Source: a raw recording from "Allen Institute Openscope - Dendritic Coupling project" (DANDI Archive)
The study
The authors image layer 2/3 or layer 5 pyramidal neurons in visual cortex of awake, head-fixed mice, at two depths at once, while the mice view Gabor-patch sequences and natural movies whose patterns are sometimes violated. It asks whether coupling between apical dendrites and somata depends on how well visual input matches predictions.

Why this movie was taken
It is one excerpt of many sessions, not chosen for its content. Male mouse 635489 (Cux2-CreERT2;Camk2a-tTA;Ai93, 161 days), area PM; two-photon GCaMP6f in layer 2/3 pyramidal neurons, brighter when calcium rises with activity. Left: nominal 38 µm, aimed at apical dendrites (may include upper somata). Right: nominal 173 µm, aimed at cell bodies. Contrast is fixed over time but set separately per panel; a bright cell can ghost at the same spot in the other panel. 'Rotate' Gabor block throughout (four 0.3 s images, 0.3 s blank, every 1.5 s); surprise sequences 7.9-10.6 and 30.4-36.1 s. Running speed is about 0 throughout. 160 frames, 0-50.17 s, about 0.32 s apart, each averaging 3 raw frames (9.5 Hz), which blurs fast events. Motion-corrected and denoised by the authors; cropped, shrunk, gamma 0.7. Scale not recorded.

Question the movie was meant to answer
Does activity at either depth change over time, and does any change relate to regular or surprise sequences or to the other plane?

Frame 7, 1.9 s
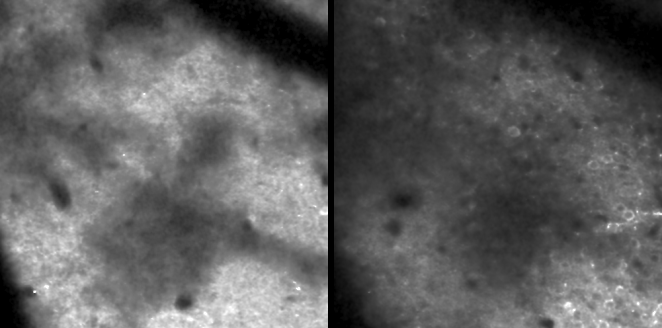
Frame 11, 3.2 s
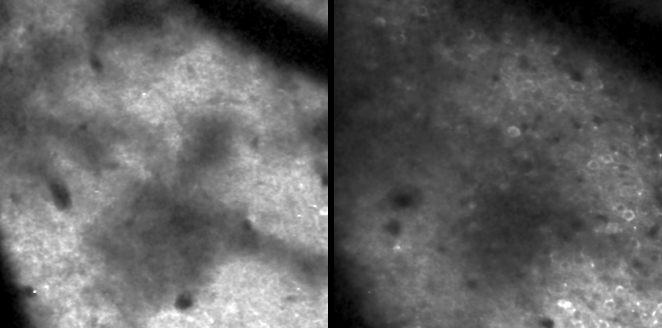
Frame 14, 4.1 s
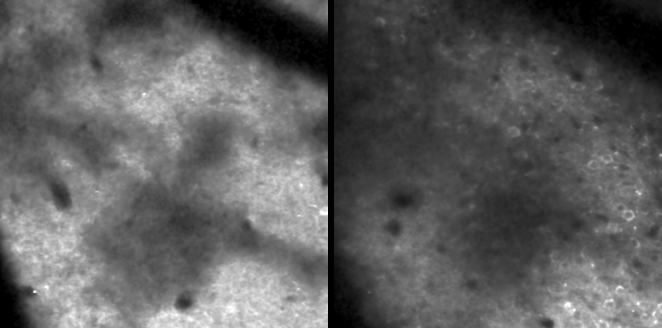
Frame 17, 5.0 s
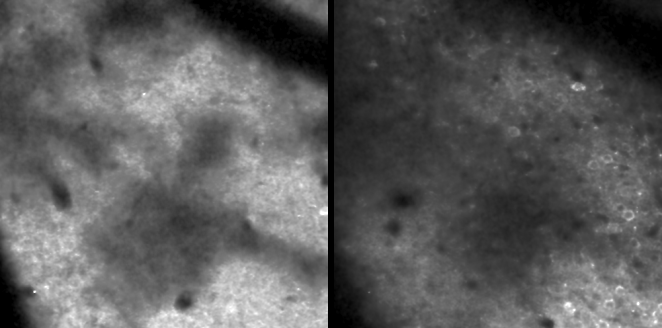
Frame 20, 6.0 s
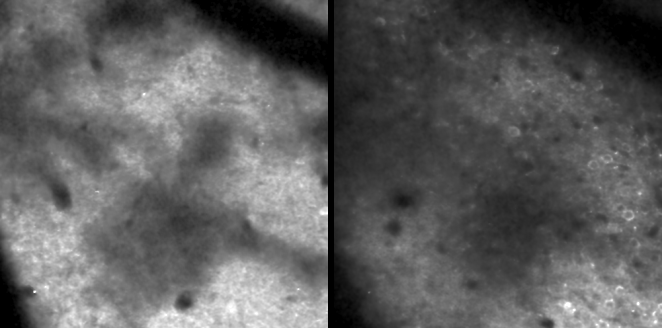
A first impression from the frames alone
Laterally displaced deep and superficial elements repeatedly light up together. Seen in frames: paired events near 1.9, 7.3, 13.9, 19.2, 25.6 and 27.3 s. The displacement is too large for same-position bleed-through. Earlier measurements gave a correlation of 0.8, well above time-shifted controls, and found correlated positions in the same mouse a day earlier. Inference: these are parts of one neuron or two elements with common input. The superficial point sometimes decays more slowly than the deep processes, so compartments of one cell may keep calcium for different times. This is the best evidence for coupling between depths in the movie.

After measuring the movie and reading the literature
Scattered neurite pieces at two depths flash together
A tiny bright spot near the brain surface and a forked fibre nominally 135 micrometres deeper and well off to one side brighten together, six times out of six in this movie and again the day before, as expected (but not proved) if both belong to one nerve cell.

What cannot be tested here comes first: no stack or tracing links the two structures, no parent cell body was seen, and the cause of the events is unknown. The claim is about one pair in one mouse.

What is seen is solid. The deep beaded processes are one forked fibre leaving the right edge. In this movie all 6 of its events are matched by the superficial point, and all 6 of the point's events by the fibre. Searching the whole superficial plane with the fibre's trace finds the point (r=0.84, null max 0.71); searching the deep plane with the point's trace finds the fibre (0.83, null max 0.62). Local background, trends, plane means and motion do not explain it. A blind pairing of all active spots in this movie alone is only borderline.

One day earlier, with other event times, the best match falls at the predicted place. There, 4 of 4 point events match but only 4 of 7 fibre events do at the threshold used. Fourteen days earlier nothing was found, in a poorly registered field. Between the first two sessions the point moved with its own plane, which speaks against a ghost; same-place crosstalk of bright cells does exist here (10 of 14), while displaced copies at the relevant offsets are rare (4 of 22, about 1 expected).

Of 18 other positions synchronous with the fibre a day earlier, 11 remain so here and 7 do not. The deep group is clear; the superficial group only reaches the edge of its controls. Other active cell bodies do not join, except a body overlapping the fibre tip that is probably contaminated. One neuron's arbor is the best reading, about 70%; two cells with common input remain possible. This is inference.

Slower calcium in the superficial compartment is not supported: the point is clipped, its unclipped halo decays about like the fibre, and a deep dot is also slow. Surprise cannot be judged: 0 of 6 and 0 of 7 events fall in such periods, but firing stopped outside them too.

Could processing produce it? Averaging three raw frames means "together" is known only to about 0.3 s. Shrinking, gamma and clipping distort amplitude and decay. The 50 s excerpt sets the small event count. Denoising could smear timing, but would not be expected to pair two distant spots in separate planes on two days (inference).

Nearest opened paper: PMC6821494, where most dendritic transients in layer 2/3 neurons coincide with global events. What is left is an untraced example in another area at two simultaneous depths.

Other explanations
1. Two or more cells with common input: about 25%. For: correlation cannot prove identity; 7 of 18 elements do not repeat; ratios vary. Against: members are thin or dot-like and other cell bodies stay silent; 11 of 18 recur.

2. Crosstalk or displaced ghost: about 2%. For: same-place crosstalk exists (10 of 14 cell bodies). At the process-to-point offsets 4 of 22 tests passed the null 95% (about 1 expected), a slight excess. Against: all but one of those passed by <=0.03; the point is one dot, not a fork; it moves with its own plane.

3. Shared neuropil swing, motion, denoising leakage: about 3%. Against: checks.

Sub-claim, superficial compartment keeps calcium longer: not supported (clipping). The day before, an unclipped deep dot (97,277) was also slow, 0.70-0.98 s, against 0.21-0.40 s for unclipped thin segments; another deep dot (143,249) was mixed: 0.32 s, not reached, 0.76 s.

Surprise link: not testable. No process event falls in a surprise period (0 of 6 and 0 of 7), but firing also stopped outside them.

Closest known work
Nearest: PMC6821494 (passages opened): L2/3 neurons in mouse motor cortex; most dendritic transients coincide with global events. Same: widespread synchronous calcium in one L2/3 neuron. Differs: identified cells with soma, motor cortex, 15 Hz. Left as new: only an example in area PM at two simultaneous depths, repeated over two days, in one mouse, identity untraced.

PMC6974354 (passages opened): L5 neurons in V1; sibling tuft branches r about 0.92, a branch of another neuron 0.13; coupling unaffected by vision or locomotion. Differs: layer, area, traced cells.

PMC12121936 (passages opened): separated ROIs with r above about 0.8 grouped as one axon. Same logic, one plane.

PMC10192216 (passages opened): discontinuous dendritic segments may form one ROI; pairs above 0.8 could be merged. One plane per mouse.

PMC9233502 (passages opened): tuft and basal dendrites of L2/3 neurons, auditory cortex, anaesthetised, traced by stacks.

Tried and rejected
Blind pairing of the 40 most active spots per plane: plain correlation had a null 95% of 0.83 in main, so the pair (0.77) did not pass. A leave-events-out version returned nothing. With clipped traces the pair gave 0.76 against null 95% 0.73 but null max 0.82; the day before 0.91 against max 0.74. So the blind search in the main movie alone is borderline; the seeded whole-plane test, its reversal and the second day carry the claim. Day-147 movie: negative and poorly registered. The 3 other-mouse movies have displaced pairs above their null 95% (19, 36 and 6), untraced and not inspected, so not used as support. Displaced-ghost, motion and same-spot copy tests: checks. Depth-dependent decay: rejected as shown.

